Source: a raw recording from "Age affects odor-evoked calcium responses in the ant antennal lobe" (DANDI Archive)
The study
The authors image the antennal lobe of living clonal raider ants (Ooceraea biroi) given five general odorants, two alarm pheromones or paraffin oil solvent, at 3% or 48%, and ask whether odour coding differs between ants about two weeks and about two months old.

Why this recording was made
It is one of many in that collection, not chosen for what it shows. A 15-day-old worker (clonal line B; ie1-DsRed, ObirOrco-QF2, 15xQUAS-GCaMP6s) is given 3% 4-methyl-3-heptanol, an alarm pheromone, triggered from 2.4 to 7.4 s. GCaMP6s reports calcium in Orco-positive olfactory sensory axons in the glomeruli. Two-photon, right antennal lobe; up is lateral, right is anterior. Top row: mean of 4 planes 25-70 µm deep; bottom: 4 planes 85-130 µm. Left: fluorescence, contrast set per row. Right: dF/F against the first 3 volumes (dark grey no change, brighter a rise, black a fall). 40 volumes, 1.21 s apart, 0-47.18 s; 0.385 µm pixels. Only 8 of 33 planes are used, so some glomeruli are missed. Planes are aligned in x and y only; depth shifts can cause flicker or mottling, and bleaching slow dimming.

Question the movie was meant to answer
Does calcium in the imaged glomeruli change around the odour stimulus in this young ant, and if so where, when and for how long?

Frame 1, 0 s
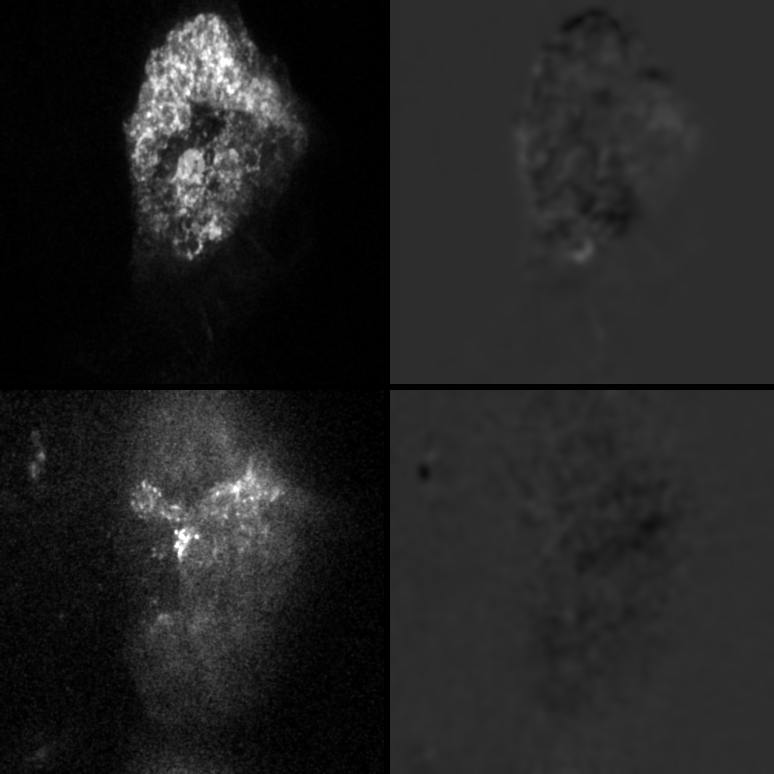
The right antennal lobe is the ant's first odour relay. Olfactory sensory neurons in the antenna send their axons here, and in insects generally, axons carrying the same receptor converge on one glomerulus, where they synapse with projection neurons and local interneurons. Clonal raider ants have about 500 glomeruli. Odorant binding opens receptor-Orco channels, spikes travel to the terminals and calcium enters; GCaMP6s in the Orco-positive axons reports that presynaptic input, not the projection-neuron output. The experiment asks which glomeruli 4-methyl-3-heptanol, an alarm pheromone, recruits in this young worker, and for how long.

The odour has not yet been triggered, so the lobe is at baseline. In the superficial planes, axon terminals pack a lateral cap of small glomeruli and a more medial cluster, several outlined as rings, around a poorly labelled core that is probably axon-poor neuropil or tracts. Deeper down, only sparse, punctate terminals stand out from haze, partly because signal weakens with depth. Resting brightness mixes indicator amount with calcium, so the bright rounded glomerulus need not be active. dF/F is nearly flat; its faint mottling and the thin crescent at the medial edge are probably slight movement, and this volume belongs to the baseline itself.

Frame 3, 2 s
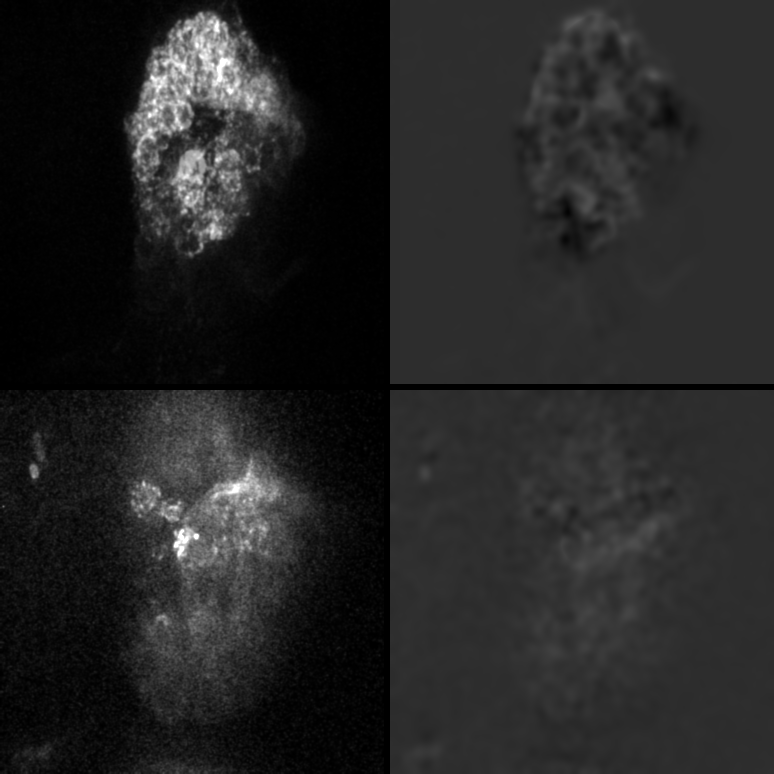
The sensory axons show no odour response yet. This volume falls at about the moment of the 2.4 s trigger, and the alarm pheromone must still reach the antenna, bind receptors and drive spikes to the terminals.

Small rises and falls do cross the lobe, but the medial glomeruli brighten at 1 s and darken now, while rims elsewhere do the reverse. Because these three volumes define the baseline, their dF/F values must cancel, so the pattern measures background variability. Brain movement in depth probably causes most of it: superficial glomerular outlines sharpen and a thin deep strand, possibly an axon bundle, comes into focus together, without any glomerulus brightening as a unit. Spontaneous firing could contribute.

The sharper rings show labelled axons concentrated at glomerular rims. In honeybees, antennal axons similarly occupy the outer cortex of many glomeruli. A convincing response should fill a consistent glomerulus and outlast this flicker.

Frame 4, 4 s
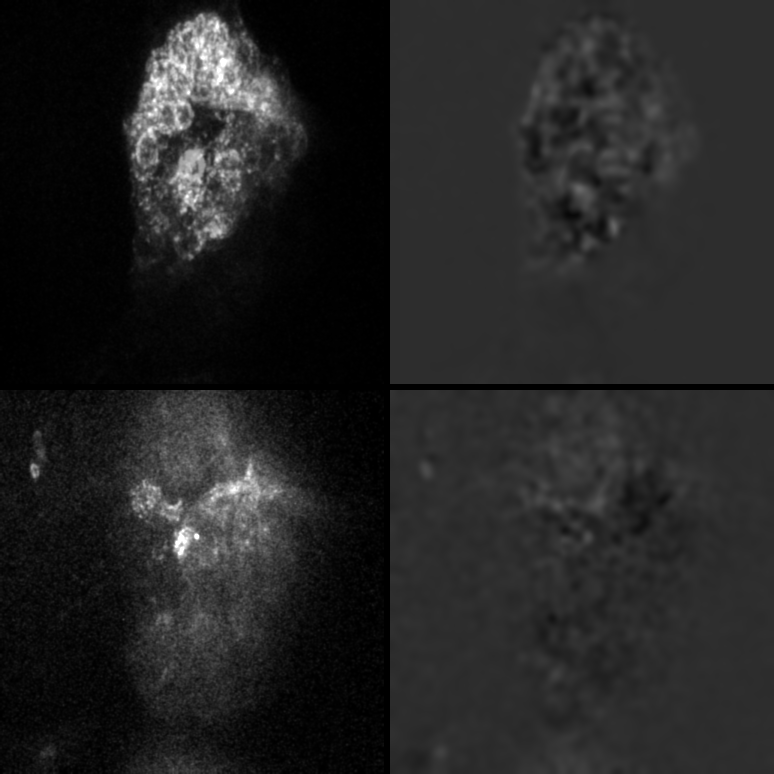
The sensory terminals still give no convincing odour response, although the valve was triggered more than a second ago. GCaMP6s can report strong spiking within a few hundred milliseconds (PMC5898788), so indicator lag alone is unlikely to hide a large response. The pheromone may not yet have reached the antenna in sufficient amount, or the receptors it activates may feed glomeruli outside these planes.

One small group of terminals just medial to the bright rounded glomerulus is raised by about 25%, the strongest superficial rise so far. That timing would suit early receptor input, but the site had already begun to brighten at 2 s, around the trigger, and it sits among interleaved rises and falls across the lobe while a medial ring of terminals loses its outline. The deep planes darken near their anterior edge. Inhibition of sensory neurons or their terminals could lower calcium, but movement in depth is the likelier cause: the strand there breaks from a smooth band into a branched outline, and a small labelled body posterior to the lobe changes from solid to ring-like in the same volume. This darkening is therefore not good evidence of odour-driven inhibition.

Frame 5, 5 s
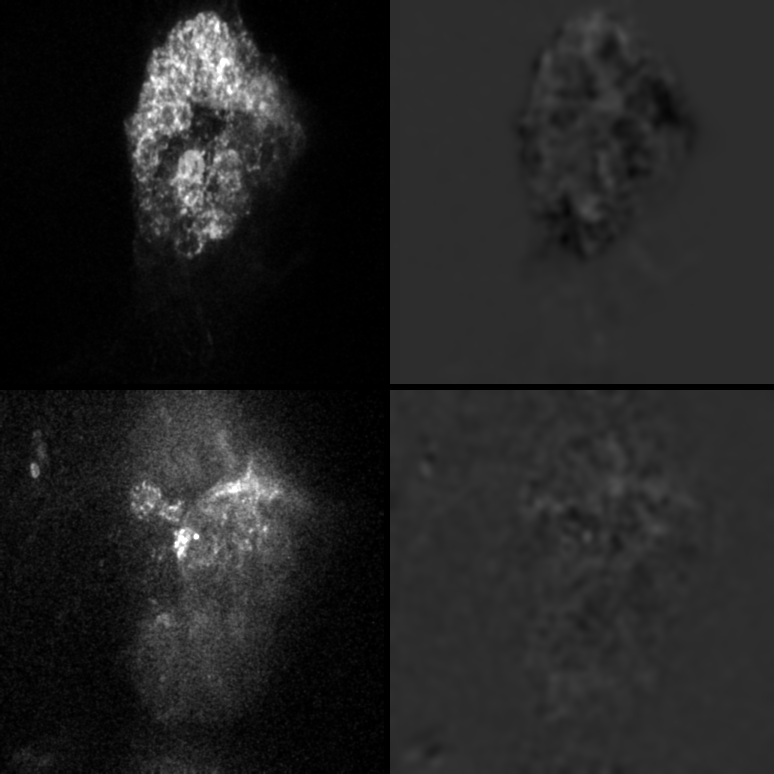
The sensory axons still show no clear odour response, about 2.4 s after the trigger and halfway through the pulse. Terminals along the anterior rim and in posterior-medial glomeruli have dimmed, but in broad patches that cross glomerular borders, whereas inhibition of one receptor class should dim its own glomerulus.

Depth movement explains this better. The deep strand is continuous again and its earlier darkening has gone in one volume, which supports the previous note's doubt about inhibition. The outline of the superficial medial ring of terminals has also returned, and thin fibres have come faintly into view beyond the lobe's medial edge.

The candidate just medial to the bright rounded glomerulus has dropped from about +25% to baseline within one volume, while the odour is still on. Only a fainter rise of about 10-15% remains, roughly 5 µm further along, so it could be a resharpened rim. If receptor input is recruiting that glomerulus, calcium should rise again there, fill it and stay up in the next volumes.

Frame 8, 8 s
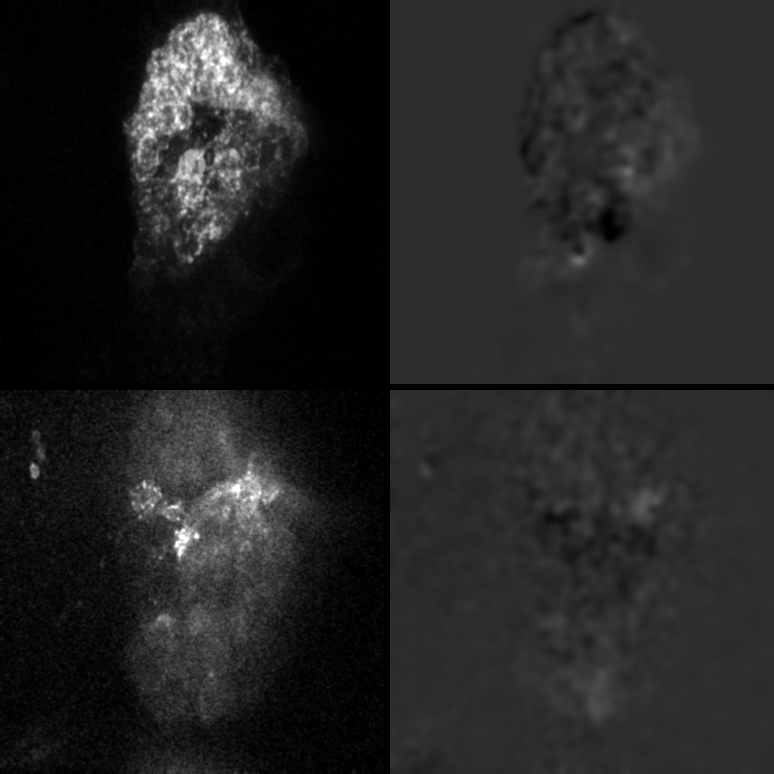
The pulse has now ended, and the sensory axons have produced no clear, lasting odour response, although two superficial sites rose at a suitable time. The patch medial to the bright rounded glomerulus strengthened into a crescent at 6 s and held the same place and about the same strength, near +33%, at 7 s, but was back at baseline by 8 s. The ring-shaped glomerulus anterior to the rounded one also brightened over most of its area at 7 s, by about 14%, and stayed partly raised at 8 s. Brief receptor-driven calcium entry at either site cannot be excluded. However, the crescent sat against a matching dark area and peaked as mottling nearly doubled across the whole lobe, while the ring's rise spread to the anterior margin by 8 s.

A compact anterior-medial patch dims at 7 s and more at 8 s, which could mean reduced presynaptic calcium. Yet the neighbouring medial ring has lost its shape, rims in the lateral cap have blurred, and the deep strand has broken into clumps, much as at 4 s. In the deep planes a small fall also appears at 6 s along the edge of the compact bright cluster and eases by 8 s. A shift or tilt in depth probably explains these changes, as well as the small deep rise at the strand's anterior end. Persistence in later volumes would argue for delayed responses.

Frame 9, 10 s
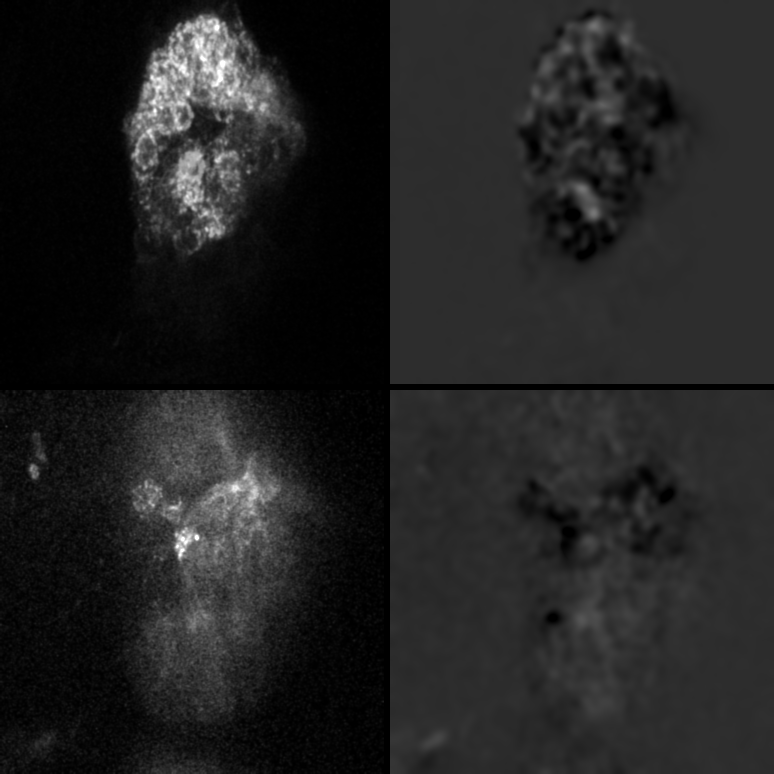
The sensory axons still give no convincing odour response, more than 2 s after the pulse. The darkening in the anterior-medial patch has largely gone one volume later as axon terminals there come back into view, the rise in the ring-shaped glomerulus has reversed to a slight fall, and the deep rise at the strand's anterior end has given way to falls. None of these passes the persistence test, which argues against lasting inhibition or delayed recruitment at those sites.

The candidate just medial to the bright rounded glomerulus has returned, as an elongated rise of about 30% over the ground it covered at 6-7 s. Late calcium entry is possible there, but the rest of the lobe has also gone back to its 6 s arrangement of rises and falls, a strong fall lies beside the streak, and the rounded glomerulus now appears drawn out medially. The fall along the edge of the compact deep cluster has deepened too, a small deep spot has vanished, and a faint streak well outside the lobe has brightened. The tissue has probably revisited the depth it held at 6 s; only a steady, glomerulus-filling rise would revive the candidate.

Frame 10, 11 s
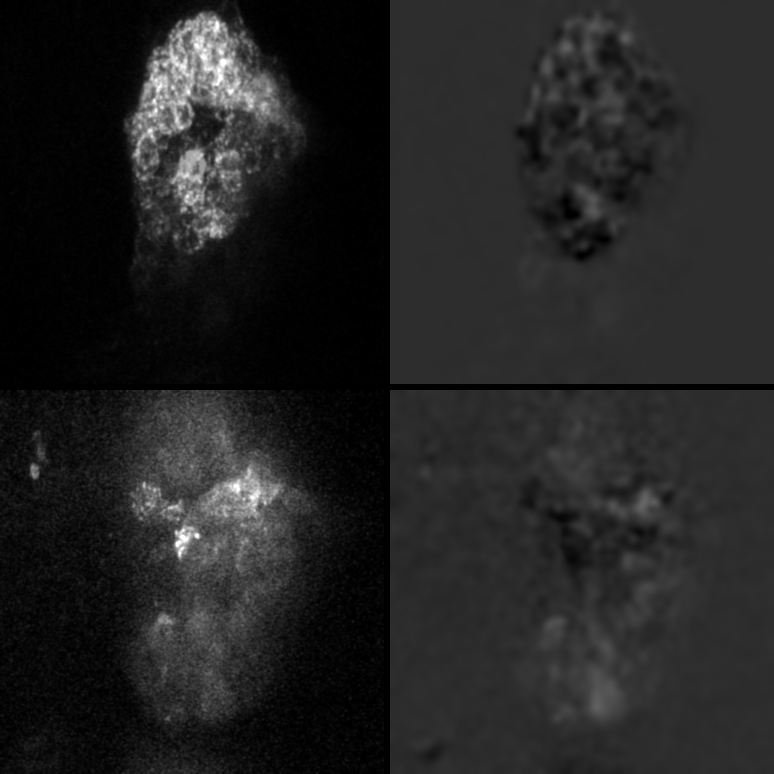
The sensory axons still show no sustained odour response, nearly 4 s after the pulse. The candidate just medial to the bright rounded glomerulus fails the test set at 10 s: its elongated rise has shrunk to a weak patch, and the glomerulus looks compact again. A short late calcium transient remains possible, but the change in outline favours tissue passing through the imaged depths.

The deep planes agree. The strand has broadened into a patch and its anterior end has swung from a fall back to a rise, while labelled material reappears near the lost spot. The faint streak well outside the lobe has gone from a rise to a fall, which antennal input to glomeruli would not explain. The diffuse medial rise has no glomerular border.

The fall at the superficial lobe's medial end does persist. It crosses several glomeruli, so a lingering depth offset is likelier than receptor-specific inhibition.

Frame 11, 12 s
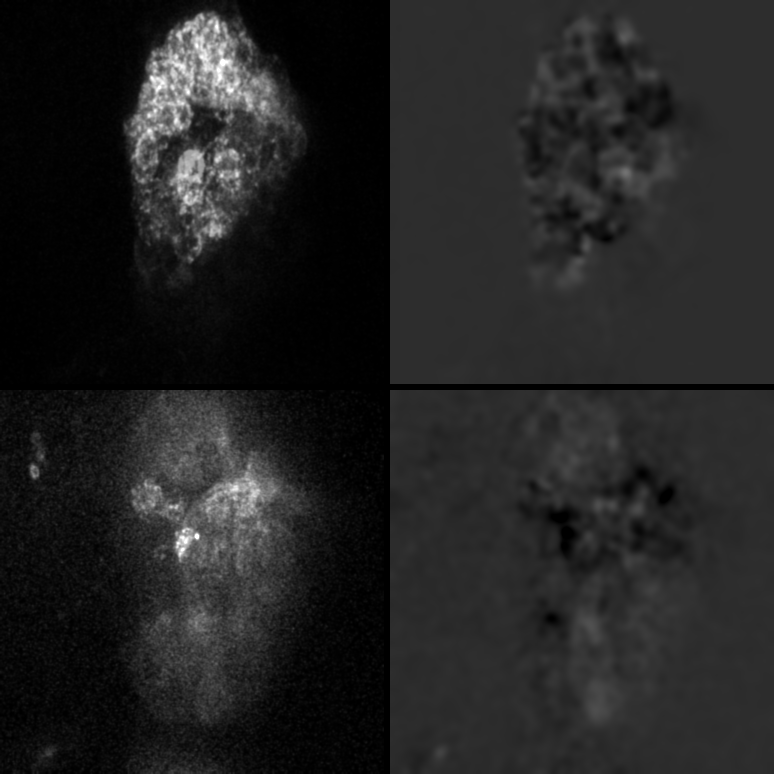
The sensory axons still show no recognisable odour response, almost 5 s after the pulse. The strongest superficial rise is again in the ring-shaped glomerulus just anterior to the bright rounded one: after a slight fall at 10-11 s its terminals have sharpened and dF/F is up by about 15%, much as at 7-8 s. Repeated calcium entry could do this, but the rise spills across to the lobe's anterior margin, as it did at 8 s, while a neighbouring anterior-lateral patch falls and the candidate medial to the rounded glomerulus fades. Two sites taking turns is what tissue moving or tilting between two depths would produce.

The medial end supports this reading. Part of its fall persists, but axon terminals now appear beyond the previous edge and give a rise there; lasting inhibition would not bring new terminals into view.

In the deep planes, the strand is a smooth arc again and its anterior end is once more bordered by falls. The posterior-medial spot has vanished, the small body posterior to the lobe has become ring-like, as at 4 s, and the streak outside the lobe has reappeared. The tissue is probably revisiting earlier depths.

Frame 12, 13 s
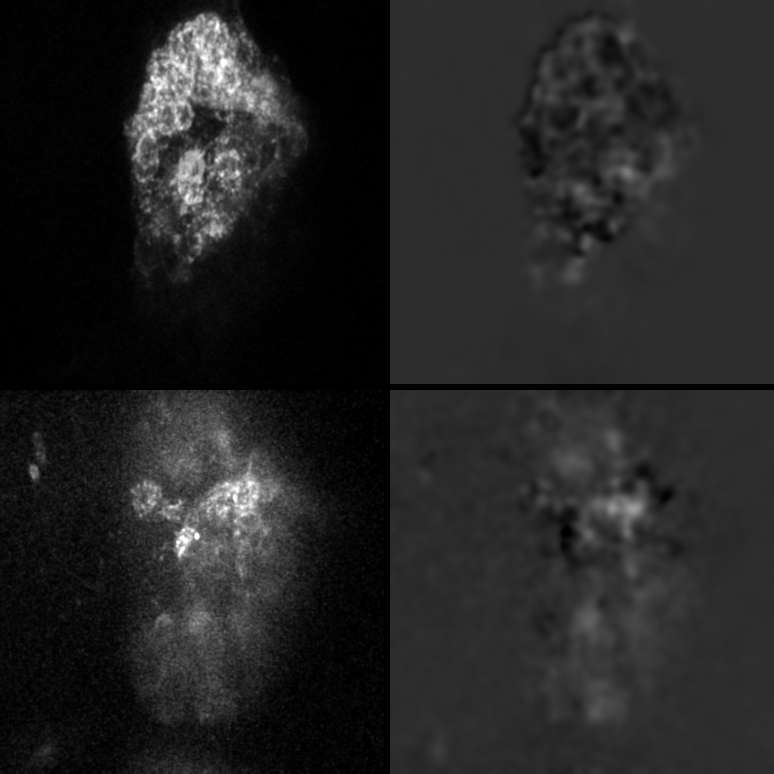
The sensory axons still show no clear odour response, about 6 s after the pulse. The strongest rise lies in the deep planes, where the strand's smooth arc has become a clumped, partly ring-like patch of terminals and its anterior end has jumped from near baseline to about +50%. Late calcium entry could brighten terminals, but here labelled structure changes with the signal, and this end has swung fall, rise, fall, rise since 10 s. The small body posterior to the lobe has turned from ring-like to solid and the posterior-medial spot has faintly returned, so the tissue is probably moving back and forth in depth, perhaps with the ant's own body movements.

In the superficial lobe, the ring-shaped glomerulus anterior to the bright rounded one stays raised for a second volume, now over most of its area, while the anterior-lateral fall weakens. That keeps it as a weak candidate for late receptor input, although the rise still reaches beyond it to the anterior margin. The candidate medial to the rounded glomerulus has also recovered to about +20%. The medial rise and neighbouring falls persist, which favours a lingering depth offset, so persistence alone cannot identify an odour response.

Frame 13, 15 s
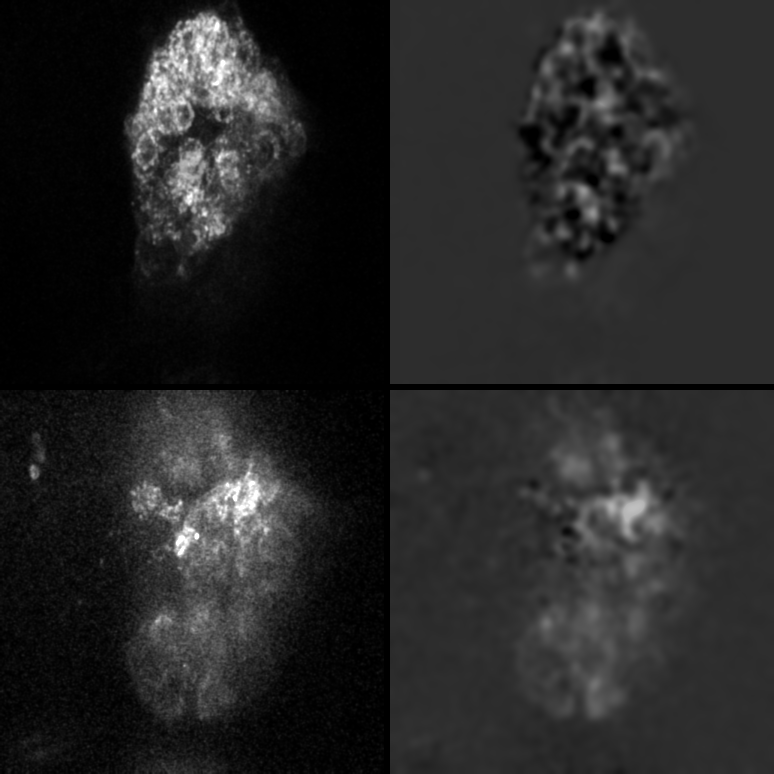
The sensory axons show their strongest rises so far, about 7 s after the pulse, but still no convincing odour response. In the deep planes the anterior end of the strand stays raised for a second volume and reaches about +80%, breaking its earlier alternation, so late calcium entry there deserves following. However, the clumped, partly ring-like patch has become a dense, branching band, and the rise follows that new shape. Fainter rises spread laterally and medially through the deep tissue, where outlines emerge from haze. One depth shift could explain both better than input to one receptor's glomerulus.

In the superficial lobe, the patch just medial to the bright rounded glomerulus doubles to about +40%, higher than at any time during the pulse. Taken alone it would be the best candidate for late receptor input, but mottling reaches its highest level across the whole lobe in the same volume, rings of terminals sharpen at the posterior and anterior edges, and the anterior-edge rise largely traces a newly visible ring. The glomerulus anterior to the rounded one has lost its clear ring, and its rise has broken up among falls. A site that brightens most when the whole lobe is most disturbed is probably reporting movement.

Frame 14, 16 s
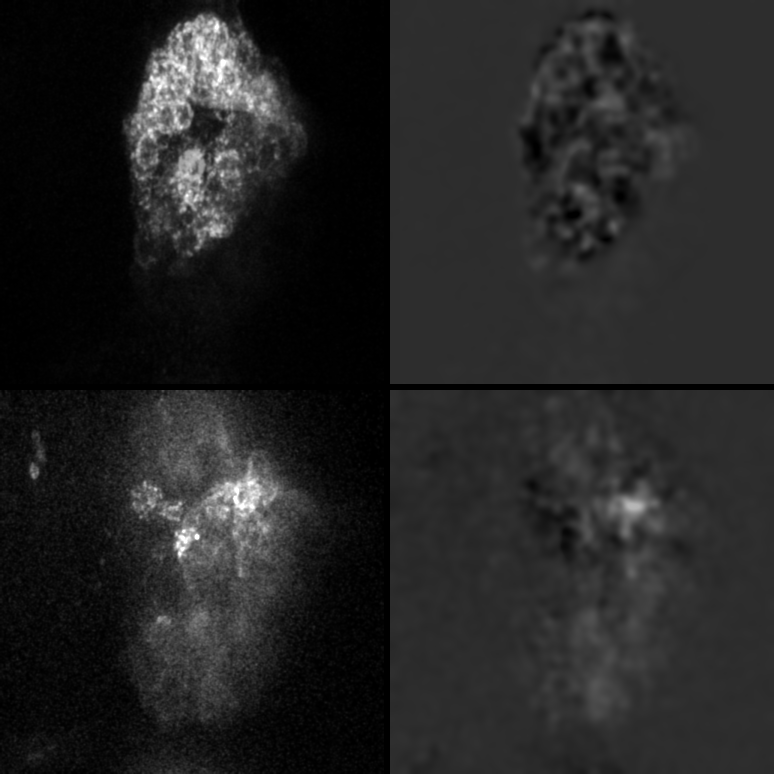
The sensory axons still show no convincing odour response, just over 8 s after the pulse. The deep rise at the strand's anterior end survives into a third volume, so it remains the most persistent deep candidate, but it has weakened and shrunk from a branching band to a compact core. Decaying calcium after a late burst of input could do this. However, the terminals there have also changed from a dense band into a clumped, partly ring-like patch, and the strand's posterior part now borders a broader fall, so signal still follows labelled structure.

The fainter lateral and medial deep rises fade in the same volume, while superficial mottling eases. At the superficial anterior edge, the ring of terminals blurs as its rise weakens, which supports the earlier view that this rise reflected newly visible axons. The faint streak outside the lobe also reappears. A partial return toward the baseline depth probably links these changes; lingering activity at the deep core cannot be excluded.

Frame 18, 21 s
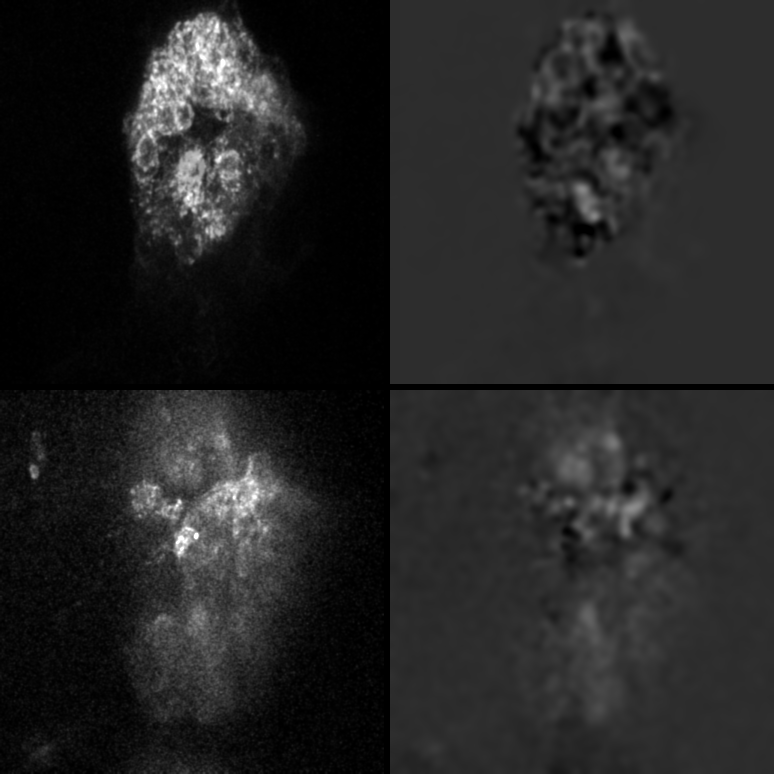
The sensory axons still show no clear odour response 13 s after the pulse, but several signals now persist rather than flip. The deep rise at the strand's anterior end has stayed raised since 13 s, though unsteadily: it dips at 17 s, recovers at 18 s and weakens again to about +45% as the labelled terminals regain a branched, arc-like outline. In the superficial lobe, the candidate just medial to the bright rounded glomerulus has built up over several volumes to about +40%. Slow receptor-driven calcium entry is possible there, but the patch is still elongated beside strong falls at the lobe's medial end, and the ring of terminals anterior to the rounded glomerulus has sharpened and risen too.

Two rounded deep patches lateral to the strand also brighten, after fading a volume earlier, as glomerulus-like outlines emerge from haze. Perhaps overlying glomeruli are moving into these planes. The partial return toward baseline depth suggested at 16 s did not last; the tissue has more likely settled at an offset, with flicker on top.

